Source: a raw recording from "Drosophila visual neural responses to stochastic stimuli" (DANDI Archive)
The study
The authors altered ion channel expression in single cell types of the fruit fly motion-detection circuit to ask how the timing of the inputs to the direction-selective T4 and T5 cells sets the speed tuning of motion detection. Mi1 is an excitatory medulla input to T4.

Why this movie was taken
It is one of many recordings of Mi1 neurons from control and manipulated flies, made during visual stimulation. This living female fly has RNAi against the potassium channel slowpoke in Mi1. Mi1 carries GCaMP6f (brighter when calcium rises), imaged by two-photon microscopy (930 nm) in the optic lobe. One grey fluorescence panel; scale not recorded. The clip is an excerpt (raw frames 4707-5486 of 11577), four raw frames averaged per movie frame: 195 frames over 0-59.69 s, about 0.31 s apart, assuming 13 Hz (the series header says 3 Hz, taken to be an error). Stimulus type and times are not stored. Frames appear already motion-corrected, so black margins and jumps can occur; 21 shifted raw frames were moved back. Smoothing is 1 px and contrast fixed; bleaching was not corrected. Stripes or uniform flicker are probably stray stimulus light.

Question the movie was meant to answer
How does calcium in Mi1 neurons with slowpoke RNAi vary over time during a visual stimulation session?

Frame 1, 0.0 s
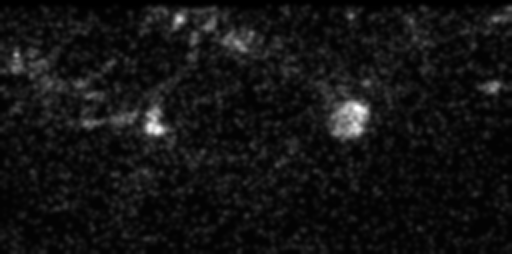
Mi1 neurons carry brightness-increase (ON) signals through the fly's medulla, one cell per visual column. In other work, photoreceptors drive L1, and L1 inhibits Mi1 (PMC6079023). When light rises, L1 releases less glutamate, so Mi1 is relieved of inhibition, depolarises and gains calcium; glutamate-gated chloride channels matter here, with GABA also contributing (PMC6845231). Mi1's cholinergic terminals in layer M10 then excite T4 dendrites, which compare inputs arriving with different delays to detect direction. Slowpoke is a BK channel that opens with depolarisation and calcium and lets potassium out, so knocking it down could leave Mi1 depolarised for longer or change how fast its signal rises and falls. GCaMP6f follows the resulting calcium, smoothed by the sensor's own kinetics.

At the start, the labelled neurons show uneven fluorescence. One process swells into a bright, lobed knot, probably an arbor or terminal. A beaded branch lies beside it, and a faint neurite runs from the knot's neighbourhood toward a second, upper arbor. A separate rounded profile is about as bright; it could be a cell body or an arbor cut across. Thin processes barely exceed the photon noise of a single frame, so gaps in them need not be real. One frame cannot separate high calcium from more sensor, so brightness here is only the baseline for later changes.

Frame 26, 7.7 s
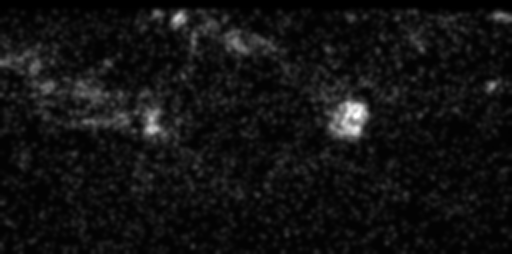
Several Mi1 processes gain and then lose signal together late in this interval, as a calcium transient would make them do. From about 5.8 to 6.2 s the patchy arbor above the beaded branch rises to about two and a half times its earlier level. The bead beside the knot and a compact bright spot in the upper arbor gain roughly 40%, and the rounded profile gains nearly 20% over the next second. By 7.7 s the bead and upper spot are back near baseline and the patchy arbor has lost most of its gain, a decay plausible for GCaMP6f, while the rounded profile is still somewhat raised.

The straight beaded strand right beside these structures stays level. A focus shift or a change in laser power should have altered it too, so calcium entry is the better explanation. Release from L1 inhibition could drive it, but nothing in the movie reports the stimulus.

The knot does something else: its lower lobe loses about a third of its signal over the interval and does not join the rise. Falling resting calcium or slow drift could explain that. Slowpoke's effect cannot be read without stimulus times and control flies.

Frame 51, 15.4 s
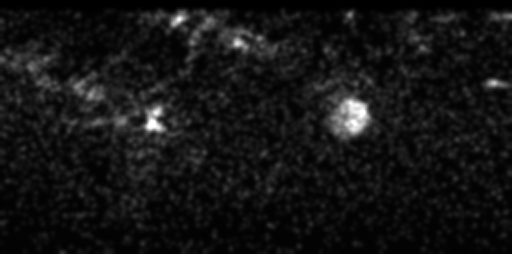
The patchy Mi1 arbor keeps producing brief signal rises, probably repeated calcium entry. Between 8.3 and 8.9 s it brightens again with the rounded profile and an oval upper profile, and all three weaken by about 9.5 s. Smaller rises follow in the patchy arbor between 10.5 and 12.3 s, without a clear partner in the rounded profile. That profile sinks to its low point around 12.6-13.8 s and climbs again by about a quarter to 15.4 s, when the oval upper profile has also been brighter. Processes that share some rises but not others may belong to different Mi1 cells, each sampling its own column.

The knot stops declining: both lobes regain signal from about 10 s, the upper one to roughly one and a half times its low. The neighbouring straight strand shows no such trend, so general focus drift is a poor explanation, though a local shift at the knot or slowly rising resting calcium remain possible.

The thin neurite to the upper arbor stands out at 10.2 s and fades, but averaged over a few seconds it is present throughout. Its flicker is mostly noise. Any slowpoke effect remains unreadable here.

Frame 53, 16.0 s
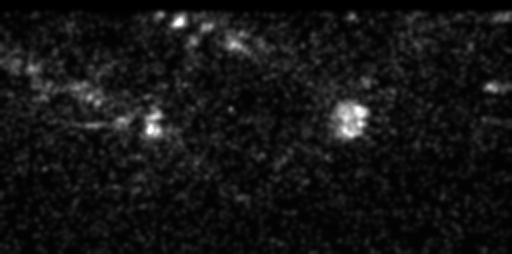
The Mi1 neurons hold their calcium roughly steady over this 0.6 s, with no rise shared between processes. The rounded profile dims slightly at 15.7 s and brightens again by 16.0 s, leaving it a little below its level at 15.4 s. Its bright patches rearrange between frames, although free calcium should even out across so small a compartment within a fraction of a second, so photon noise explains them better than separate calcium hot spots.

The knot's lobes and the neurite near it change by no more than the noise of single frames, which for so thin a neurite is about 30%. Its sharper look at 16.0 s therefore says little about calcium or focus. At this scale, a change in response timing from slowpoke loss cannot be seen.

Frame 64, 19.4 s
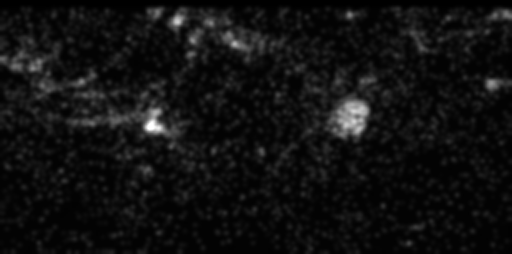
The Mi1 neurons return toward a quiet level: the patchy arbor loses about half its signal between 16.0 and 19.4 s and the rounded profile drifts down by roughly 15%, while the upper spot stays within its noise. A gradual fall in calcium after the earlier rises could do this. The knot's upper lobe is weakest around 18 s and only partly recovers, while its lower lobe keeps its signal.

The thin neurite to the upper arbor looks clear in some frames and broken in others, but it is continuous when these frames are averaged, and so are the strands beside it. Too few photons from a thin process explain the flicker better than calcium transients or a brain moving in and out of focus.

The brighter rim of the rounded profile at 17.2 s is equally brief. A rim would be expected if GCaMP6f were excluded from a nucleus, but the averaged profile is filled to its centre, so the rim does not favour a cell body. A faint strand below the profile is steadier and could be its neurite or a passing one. Any slowpoke effect remains unresolved.

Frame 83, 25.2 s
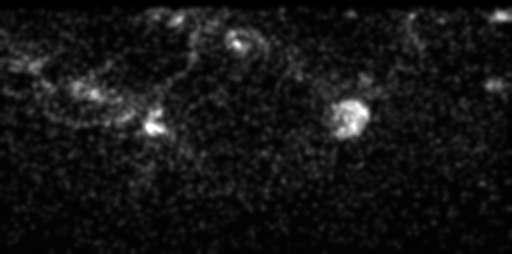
The Mi1 neurons stay quiet until 24.9 s, and then calcium probably rises in several processes within one frame. At 25.2 s the patchy arbor more than doubles, the rounded profile gains nearly a fifth, and the oval upper profile and the bead brighten less. A light increase releasing Mi1 from L1 inhibition could produce so sudden an onset; spontaneous activity or another input could too, because the stimulus is not recorded.

Focus movement fits less well. The straight strand beside the patchy arbor does not brighten, and the new signal sits on structures already faintly present in earlier seconds. The arc around the bright spot in the oval upper profile is also there in averages of the quiet period, so it marks a fixed branch seen more easily at higher signal, not a new tissue depth.

The compact upper spot has not joined by 25.2 s, so the response is not uniform across the labelled processes, as expected if they include more than one cell. The knot follows its own course, its lower lobe gaining slowly through the interval. Slowpoke's role cannot be read from this onset.

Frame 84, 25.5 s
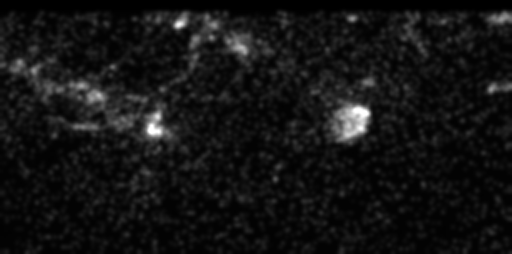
The Mi1 processes keep most of their raised signal 0.3 s after the onset. The patchy arbor and rounded profile lose only a few per cent and the oval upper profile slightly more, which is as much decay as GCaMP6f would allow in so short a time if calcium entry had already slowed. The compact upper spot gains a little, within its noise.

The upper profile's arc fades and its bright spot looks more slanted, and the strand below the patchy arbor looks sharper. These thin details change with the photon noise of each frame, so they do not show that the tissue moved. A fall across the bright processes over the next second or two would be the useful test of calcium. Slowpoke's effect is unreadable at this scale.

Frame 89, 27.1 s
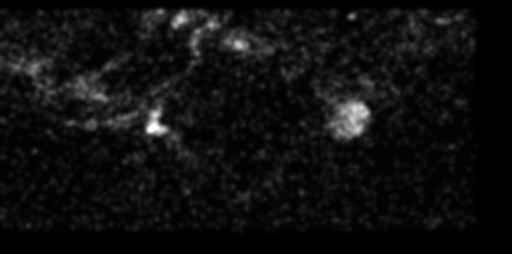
The raised Mi1 signal now decays, as a calcium response should. The compact upper spot, bead and swelling atop the neurite reach their highest level at 25.8 s, later than the patchy arbor and rounded profile, and by 26.5 s they have lost about a third. The rounded profile falls back close to its earlier level by 27.1 s. The patchy arbor drops by about a quarter but stays well above baseline, so calcium may still be entering there.

The lag between the two groups is about 0.6 s. Neighbouring columns could receive a light change at different times, or the signal could differ between compartments of one cell; the movie cannot choose. The straight strand stays level throughout, which argues against a shared change in focus.

At 27.1 s the brain has shifted sideways, judging by the correction margins, so the small process at the far edge has left the imaged area rather than lost calcium. The knot keeps its signal and takes no part in the decay. A faint process leaves its other side, so the knot is probably a branching or varicose part of an arbor. Slowpoke's effect stays unresolved.

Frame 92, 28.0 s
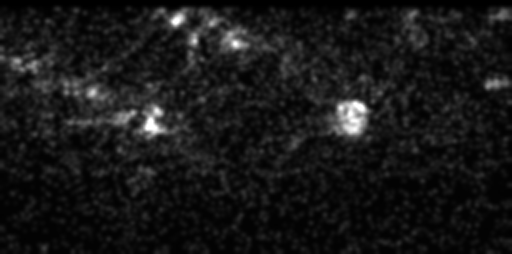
Calcium probably rises again in the same Mi1 processes. By 28.0 s the compact upper spot, the bead, the swelling atop the neurite and the oval upper profile have all brightened above their levels at 26.5-27.1 s, and the rounded profile has gained about a tenth. The patchy arbor had stayed high since 25.2 s. Stray light also lifts the whole panel briefly at 28.0 s, but the gain remains after that is allowed for, and the straight strand beside the bead hardly changes.

As the correction margin closes, the small process at the far edge reappears at 27.7 s and is a streak again by 28.0 s, supporting the view that it left the imaged area rather than lost calcium.

The knot's lower lobe reaches its highest level so far, continuing a slow climb of many seconds that the faster events do not share. The neurite to the upper arbor looks broken in single frames, though not in the average. The rounded profile's patchy rim is likewise noise and does not show a nucleus. Slowpoke's effect remains unreadable.

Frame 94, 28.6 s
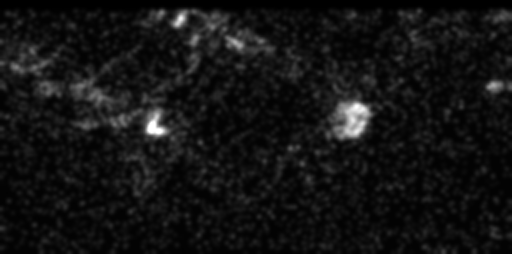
The newly raised Mi1 signal falls a little within 0.6 s: the compact upper spot loses about a fifth and the bead about a third from 28.0 to 28.6 s, and the oval upper profile dims too. The patchy arbor and rounded profile barely change. A partial calcium decay in one set of processes would look like this, although 0.6 s is short and the noise of single frames is large.

The upper profile's arc shows at 28.3 s and is lost by 28.6 s as the profile dims. The arc is a fixed feature of that arbor, so it tracks how bright the profile is and not how deep the tissue lies.

The knot's lower lobe stays near its highest level while the upper lobe loses about a third. Both lobes have risen and fallen together over longer stretches, so one dim frame may not mean much. The rounded profile looks broader without its patchy rim, but neither appearance identifies it. Slowpoke's effect remains unreadable.

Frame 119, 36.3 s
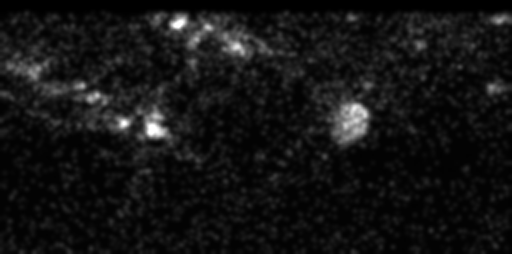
The Mi1 processes complete one raised episode, fall quiet and start another. The compact upper spot, bead and patchy arbor are high again from 28.9 to about 29.8 s, then drop together by 30.5-30.8 s. They stay low until 35.4 s, apart from a brief rise centred on 34.2 s that is strongest in the patchy arbor. At 35.7 s, within a single frame, the upper spot and bead nearly double, the patchy arbor doubles and the swelling atop the neurite gains about 40%. All are still high at 36.3 s.

So abrupt and widespread a gain fits calcium entering through voltage-gated channels, perhaps as L1 inhibition lifts. The straight strand and an arbor farther along do not brighten, and no labelled structure disappears, as would be expected if the tissue had moved to another focal plane. The neurite between the upper arbor and the bead is stronger too, so these varicosities may belong to one cell.

The rounded profile gains only about a tenth, and the knot's lower lobe, past its slow peak near 29 s, is unaffected. Each could belong to a cell that was less active here. Slowpoke's effect remains unreadable.

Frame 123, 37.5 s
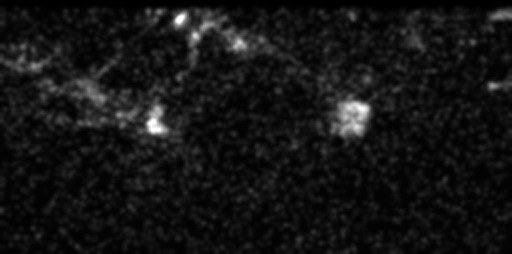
The Mi1 varicosities keep much of their raised calcium signal and begin to lose it gradually. From its peak at 35.7 s to 37.5 s the bead loses nearly half its signal and the compact upper spot about a fifth, while the patchy arbor and the swelling atop the neurite fall little or unevenly. A decay spread over seconds is slower than GCaMP6f alone should impose, so calcium is probably still entering. Delayed repolarisation after slowpoke loss could contribute, but so could a lasting stimulus, and this movie cannot tell them apart.

The bead's blurred and crossing appearance at 36.6-37.2 s comes from a bead, the neurite and the straight strand lying together, each flickering with photon noise. The neurite runs from the upper arbor past the knot to the bead and patchy arbor. Its course there suggests that the knot belongs to a different branch or cell, which would explain why the knot does not follow their changes.

The rounded profile loses a small gain without changing otherwise. Faint strands near it at 36.9 and 37.5 s show too weakly to tell whether either joins it, so its identity stays open.

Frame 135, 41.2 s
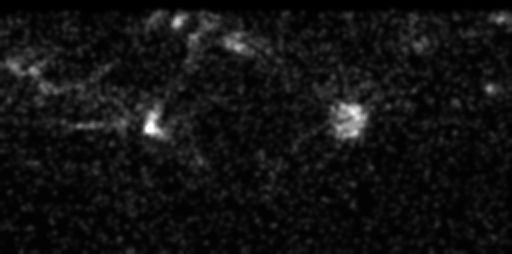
The raised Mi1 episode ends here. The compact upper spot, bead and swelling atop the neurite fall unevenly and are near their quiet levels by 40.3-41.2 s. The patchy arbor dims first, rises again at 39.1-39.7 s with smaller gains in the upper spot and rounded profile, and then loses more than half its signal by 40.6 s. Calcium entry probably slowed in steps until pumps and the sensor's decay brought the signal down.

The straight strand below the patchy arbor stays at the same level and in the same place throughout, and the thin branches within the arbor remain faintly visible when frames are averaged. The arbor has therefore lost signal and has not moved out of the focal plane.

The rounded profile also drops from a brief high at 39.7 s, by about a fifth, so it sometimes shares the patchy arbor's activity. The knot's lower lobe stays bright and drifts down only slightly, and its changing outline is mostly noise, so neither general calcium clearance nor bleaching is evident. Faint strands near the rounded profile do not settle what it is. Slowpoke's effect remains unreadable.

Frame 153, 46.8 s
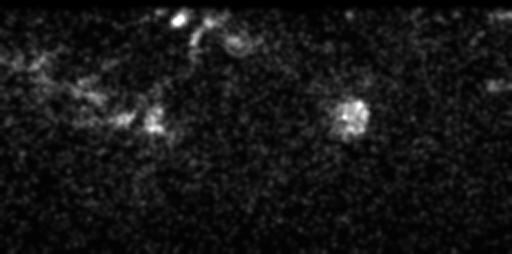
A new shared rise builds in the Mi1 processes after several quiet seconds. The compact upper spot starts up at about 44.6 s and roughly doubles by 45.2 s, when the bead and the swelling atop the neurite have also gained about half. All three, with the patchy arbor, dip at 45.8 s and climb again to a high level by 46.5-46.8 s. Because they dip and recover in step, they probably share one source of calcium entry, either as parts of one cell or as cells driven together.

The upper profile's arc shows again at 46.8 s simply because the arbor is brighter; it is a fixed branch. The straight strand has changed little since 45.2 s and the rounded profile gains only briefly, at about 45.2-45.5 s, so a return to another focal level is a poor explanation.

The knot's lower lobe has weakened since about 43 s and does not follow the bead, although the two lie close together. The straight strand ends at the bead, and the neurite from the upper arbor also reaches it, so the bead is probably a varicosity where branches meet. Slowpoke's effect remains unreadable.

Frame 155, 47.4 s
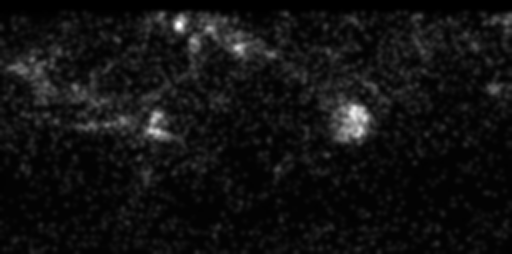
The Mi1 processes lose signal together: from 47.1 to 47.4 s the compact upper spot and the swelling atop the neurite fall by about a quarter, and the patchy arbor and bead by about a third to two fifths. Structures this far apart dropping in one frame suggests that calcium entry paused in all of them, and the speed is plausible for GCaMP6f. The straight strand also dips a little, within its noise, and the rounded profile changes by less than a tenth, so a small contribution from movement or a dimmer frame cannot be excluded.

The knot's lower lobe also drops by about a quarter, unlike its usual independence, and seems to sprout a faint forked process. One frame is too noisy to say whether that process is new; a faint tail leaves the knot there in earlier seconds too.

At 47.1 s the neurite from the upper arbor is continuous and passes beside the knot toward the bead, as its average course does. It therefore probably serves the bead and patchy arbor, which share the upper spot's changes. Slowpoke's effect remains unreadable.

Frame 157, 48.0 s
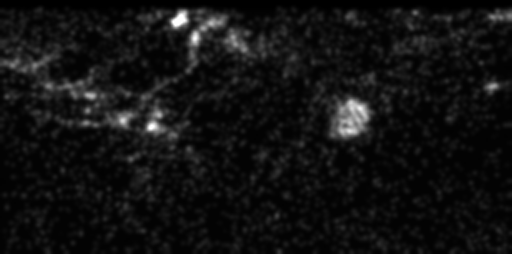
The Mi1 arbors regain their signal together. In the single frame from 47.7 to 48.0 s the compact upper spot gains about half, the bead about 70%, and the swelling atop the neurite and the patchy arbor more than half. Falling and returning in step within 0.6 s is what brief pauses in calcium entry would produce, for example under a flickering stimulus, although no stimulus is recorded here.

The straight strand and the rounded profile do not join the gain and the knot's lower lobe even dims, so the change is specific to one set of processes. A return to a better depth, or a steadier brain during averaging, should have sharpened the straight strand as well.

The neurite stands out as a continuous line from the upper arbor to just above the gap between bead and knot. It links the very structures that rise together, which supports the idea that they are parts of one Mi1 cell, with activity spreading along the neurite between its arbors. Slowpoke's effect remains unreadable.

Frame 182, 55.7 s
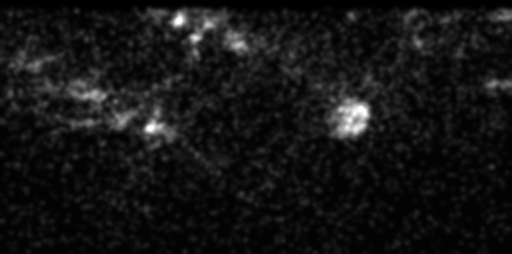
The Mi1 processes end a raised episode, spend about three seconds at their quiet level and begin another. The compact upper spot, bead and swelling atop the neurite stay high until 49.8 s, then fall over about a second and are back near baseline by 51.1 s; the patchy arbor follows by 51.7 s. What looks like a shared dip is therefore mostly a return to the level seen before 44.6 s. At 54.5 s the patchy arbor nearly triples in one frame, and by 55.4 s the upper spot and bead have doubled too. The rounded profile gains about a fifth by 55.7 s.

Reduced and then renewed calcium entry explains this well, with L1 inhibition of several cells one possible cause. The straight strand and the more distant arbor hold steady, so neither focus nor excitation light has changed much.

The knot is truly lower than before: both lobes sink to their weakest at about 52-54 s and only partly recover, the latest part of a slow fall lasting more than 20 s. A tail leaves the knot at 54.5 s and a faint strand continues from it at 55.7 s, as expected of a branch point. Slowpoke's effect remains unreadable.

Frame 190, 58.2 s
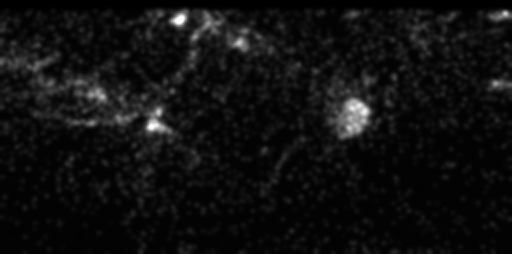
The Mi1 processes remain in the raised state that began at 54.5 s, with a brief partial fall. The compact upper spot loses about a quarter at 56.9-57.2 s and recovers by 58.2 s, and the patchy arbor is lower at 57.2-57.5 s and high at 57.8 s. The bead declines slowly throughout and does not recover with them. A pause in calcium entry could explain the fall, but the brain shifts sideways at 56.9-57.2 s, judging by the correction margins, and movement during averaging would blur small bright structures. This dip is therefore weaker evidence than earlier shared changes.

The knot's upper lobe strengthens to 56.9 s and then shrinks while the lower lobe stays bright. The peak coincides with the sideways shift, so it may not be calcium.

The thin curved process below the rounded profile is clearest at 58.2 s, but averaging shows it at a similar strength earlier in the movie. It points toward the profile and could be a cell body's primary neurite. The neurite from the upper arbor again passes just above the knot. Slowpoke's effect remains unreadable.

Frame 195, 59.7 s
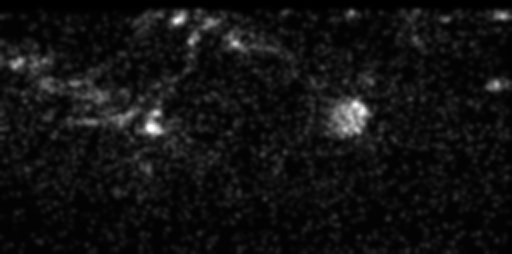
The Mi1 processes finish with one more shared rise and decay. At 58.8 s the compact upper spot, bead, swelling atop the neurite and rounded profile are all at a local high, and by 59.7 s they have dropped: the upper spot by about two fifths, the bead and swelling by about a quarter to a third, the rounded profile by a fifth. The patchy arbor peaks one frame later and also falls. Less than a second is a plausible decay for GCaMP6f, so calcium entry has probably slowed again. The knot fluctuates on its own.

The curved process below the rounded profile is faint here, yet over the whole minute it forms a continuous line from near the profile, dipping and then rising weakly toward the knot. That favours a cell body with its neurite, but the averaged profile has no dark nucleus and its signal does not follow the knot's, so the link is unproven.

Across the minute, the upper arbor, bead and patchy arbor rise and fall together several times while neighbouring strands stay level. These look like Mi1 calcium transients, but their link to light, and slowpoke's effect on them, would need stimulus times and control flies.

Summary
Mi1 neurons pass brightness increases to T4 dendrites. From other work, a light rise reduces L1's glutamate release, so Mi1 is relieved of inhibition, depolarises and gains calcium, which GCaMP6f reports after some smoothing (PMC6079023, PMC6845231). Slowpoke normally helps repolarise neurons, so its knockdown could change how Mi1 responses rise and fall.

Over the minute, one set of processes brightened and dimmed together: a compact spot and swelling in the upper arbor, the neurite leaving it, the bead beside the knot and the patchy arbor. They were raised briefly at 5.8-7.4 s and then at about 25.2-29.8, 35.7-40, 44.9-49.8 and 54.5-59.4 s, reaching roughly 1.4 to 2.5 times their quiet level, though the upper spot and swelling rose less in the first two episodes. Onsets often took one or two frames and the final falls about a second or more. The straight strand beside them and another arbor stayed level, and no structure was replaced by another, so calcium explains these episodes better than focus movement. The rounded profile joined some of them weakly. The knot instead climbed slowly to about 29 s and sank to about 54 s.

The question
The movie answers the question in part. Mi1 calcium probably varied in several episodes lasting seconds, with faster modulation inside them, and not uniformly across the labelled processes. The frame at 25.2 s shows a sudden onset in the patchy arbor. Those at 36.3 and 41.2 s show the raised and quiet states. Those at 47.4 and 48.0 s show structures far apart falling and returning together within 0.6 s. Flicker of the thin neurites is mostly photon noise, since averaged frames show them in place throughout. Whether the episodes follow the stimulus cannot be known, because its times are not stored. Their length cannot be credited to slowpoke loss either: a fly of the same dataset with a different manipulation, RNAi against a nicotinic receptor, also showed rises lasting seconds.

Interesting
First, the bead and the upper spot, in different arbors, follow each other closely (correlation about 0.8), and a neurite runs between their arbors, bypassing the knot. They are probably parts of one Mi1 cell, with the patchy arbor partly belonging to it. I am fairly confident of the synchrony and less so of the single cell. Sparse labelling with tracing would test it.

Second, the labelled processes do not form the regular columnar array expected of Mi1. Another fly with the same slowpoke RNAi does show regular layers and columns, while a third looks irregular. The plane of section or sparse labelling is therefore a likelier cause than the knockdown. A z-stack with a layer marker would test this.

Third, the rounded profile has a thin curved process below it that leads faintly toward the knot, as a cell body's neurite might. Yet it shows no dark nucleus in the average, and it shares brief rises with the patchy arbor more than with the knot. It could be a cell body, a large arbor cut across or an unhealthy, calcium-loaded cell. My confidence in any of these is low. A nuclear marker, tracing and a calcium-insensitive reference fluorophore would separate them.

